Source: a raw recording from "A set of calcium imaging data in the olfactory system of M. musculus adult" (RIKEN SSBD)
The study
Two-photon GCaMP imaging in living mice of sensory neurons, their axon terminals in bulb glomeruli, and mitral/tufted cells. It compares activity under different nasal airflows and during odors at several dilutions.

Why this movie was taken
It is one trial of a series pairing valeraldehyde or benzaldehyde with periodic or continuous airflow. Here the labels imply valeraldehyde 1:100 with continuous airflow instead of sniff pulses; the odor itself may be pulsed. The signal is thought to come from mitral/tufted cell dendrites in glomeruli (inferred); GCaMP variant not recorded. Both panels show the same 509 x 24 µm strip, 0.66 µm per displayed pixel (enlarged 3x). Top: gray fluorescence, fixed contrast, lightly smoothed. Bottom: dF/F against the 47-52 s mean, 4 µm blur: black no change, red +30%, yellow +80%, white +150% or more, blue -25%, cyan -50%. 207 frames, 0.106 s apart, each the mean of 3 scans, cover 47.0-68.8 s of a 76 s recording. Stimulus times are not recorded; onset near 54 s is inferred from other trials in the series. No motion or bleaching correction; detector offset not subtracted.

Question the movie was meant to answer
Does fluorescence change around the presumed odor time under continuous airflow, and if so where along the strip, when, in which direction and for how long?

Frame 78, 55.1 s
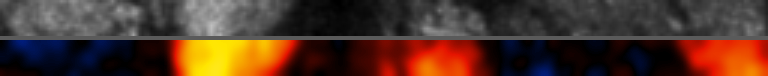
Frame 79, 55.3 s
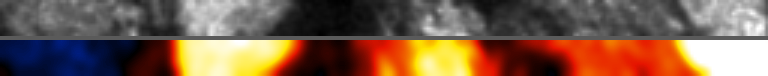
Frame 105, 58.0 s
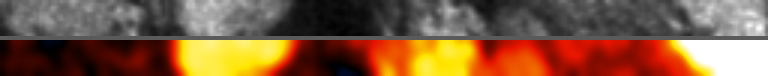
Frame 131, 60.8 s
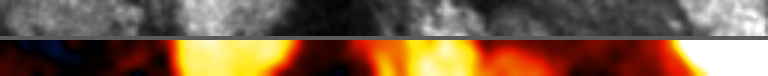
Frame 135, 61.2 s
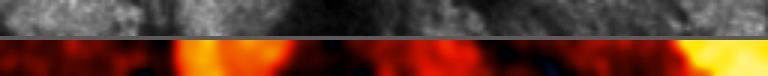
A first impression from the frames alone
Antiphase pulses have a positive mean and stay raised after odor offset, so they look like inhibition followed by rebound or late excitation. Seen, partly from the measurements in the notes: the glomerulus dips 4% at 55.1 s and about 8% at 55.3 s while neighbours switch on. It then swings between roughly -4% and +14% (centred above baseline), remains near +10% at 61.2-61.3 s, is still weakly raised to about 62.0 s, and slips below its mean by 62.5 s. Pure phasic inhibition from a resting baseline would return to baseline at each trough, not above it. Inference: each odor pulse may suppress the tufts and then release a rebound or an off-response of receptor neurons, or there may be slow excitation delayed by about half a cycle with an initial inhibition. This differs from the lateral-inhibition-only reading in the notes.

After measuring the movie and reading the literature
Odor-suppressed glomerulus also brightens between odor pulses
One odor-processing unit of a mouse's olfactory bulb dims each time its neighbours light up with an odor pulse under steady airflow, and brightens above rest in between, while its raised average brightness looks mostly like glow spread evenly over it rather than stronger activity of its own bright structures.

The tests that would name the mechanism cannot be run here: pulse interval never varies, and receptor input, glutamate and stimulus times are not recorded. The data concern one glomerulus in one field.

Within that limit, the first reader's observation holds. When valeraldehyde arrives under continuous airflow, the brightest resting glomerulus falls within a frame of its neighbours' rise, to about -13% against 2% frame noise. It then alternates with them for ten pulses. Its average is raised in 9 of 10 cycles. It stays 6% up just after the last pulse, then sinks below rest. The early fall and antiphase occur in 4 of 4 continuous trials with two odors. The raised mean is absent in one of two periodic trials, where valeraldehyde lowers it by 8%.

The argument needs a correction. The valeraldehyde troughs lie 3-7% below rest, not above it. And the raised mean has a different spatial form from the pulses. The swing follows the brightness of the glomerulus's structures; the mean excess is a uniform layer. Texture contrast, which ignores such a layer and passed injected controls, gives a mean change of -3, -6, 0 and +2% where plain fluorescence gives +4 to +9%. Diffuse light from lateral dendrites is a described contaminant. One half of the glomerulus does show positive gain, so a small in-focus rise remains possible.

The peaks survive. With phase chosen from other cycles, gain exceeds rest in 36 of 36 analysed continuous-airflow cycles, by 9-12%, above the same procedure before odor (1.7-6.2% at most). In periodic airflow it does not exceed the air-driven peaks. The elevation after offset is only suggestive in gain, since it depends on registration and window.

Could processing make this? Three-scan averaging and smoothing blur time to 0.1 s and space slightly; they cannot create an antiphase at the pulse rate that is absent before odor. Out-of-focus light in the raw data can create the raised mean, and probably does. The excerpt ends at 68.8 s, so recovery is not seen.

Neither prompt suppression nor delayed excitation alone fits. A small dip with a large overshoot in both benzaldehyde trials argues against rebound as the only cause. Suppression followed by a rise above rest is known in odor-inhibited cells near glomeruli (PMC3578271), and per-inhalation M/T suppression too. What remains is a per-pulse version in one M/T glomerulus, possibly already plotted in the source paper, which could not be opened.

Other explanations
Probabilities overlap where mechanisms can coexist.
1. Delayed excitation with early inhibition, no rebound. For: G4 and G5 show intermediate lags; large first overshoot in Bz. Against: delayed copy alone fits poorly. About 0.35 as main source of the positive phase.
2. Post-inhibitory rebound alone. For: peak follows each dip and the last pulse. Against: Bz dips of -10 and -8% precede overshoots of +32 and +26%, while Val dips of -13 and -16% precede only +12 and +8% (2 trials each). The Bz post-odor plateau is not good evidence here: its unregistered gain returns near zero within about 3 s and is +4% registered. About 0.15.
3. Phasic suppression only, everything positive being glow. For: uniform excess, mean gain near or below zero. Against: gain peaks above rest in 36 of 36 analysed continuous-airflow cycles. About 0.15.
4. Reduced receptor drive, then receptor off-response. Untestable here. About 0.15.
5. Motion, detector sag or display processing. Against: registration leaves the result; the dip scales with structure; G1 swing is similar when G6 is a third as bright. Under 0.03.

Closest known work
Nearest, opened at passages: PMC3578271. Juxtaglomerular neurons inhibited by odor, 4 of 7 with rebound firing above prestimulus level; OFF cells; inhibited glomerular neuropil. Same: suppression, then rise above rest. Differs: single cells and single odor applications with a synthetic dye. What is left as new is small: the pattern repeating with each odor pulse in one M/T glomerulus.
Also opened at passages:
- PMC6597857: inhalation-linked suppression in 9% of mitral and 2% of superficial tufted cell-odor pairs; no rebound in passages read.
- PMC8578712: suppressed M/T glomeruli; APV+NBQX replaces suppression by a slow tonic increase.
- PMC8059884: suppressed (7.2%) and biphasic (3.5%) glutamate input; suppression often reflects less excitatory drive.
- PMC8127944: diffuse fluorescence from M/T secondary dendrites.
- PMC3610170: apparent offset responses from sniff bursts in awake mice.
Not opened: PMC6474342 (Economo 2016) is not in the open collection.

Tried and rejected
- 'Troughs stay above baseline': rejected for Val. In Bz later plain troughs are near 0 (-1.8 to +3.8%), but gain troughs are below rest.
- Peak gain as a selection effect: picking bright frames alone gives +3 to +4% before odor in continuous trials; phase chosen from other cycles still gives +9 to +12%.
- Drift lowering the texture gain: registration moves mean gain by 2 points or less; a check (another region and reference) gave -1, -3, +3, +5%.
- Motion, repeats, detector undershoot: rejected.
- One kernel for both odors: Val R2 0.89 and 0.84, Bz 0.48 and 0.48.
- Fixed delay against scaling: impossible, one pulse interval.
- A check failed on a missing module.
Corrected from the first submission: Val_22 starts one frame later; the Bz plateau is no longer used against rebound.

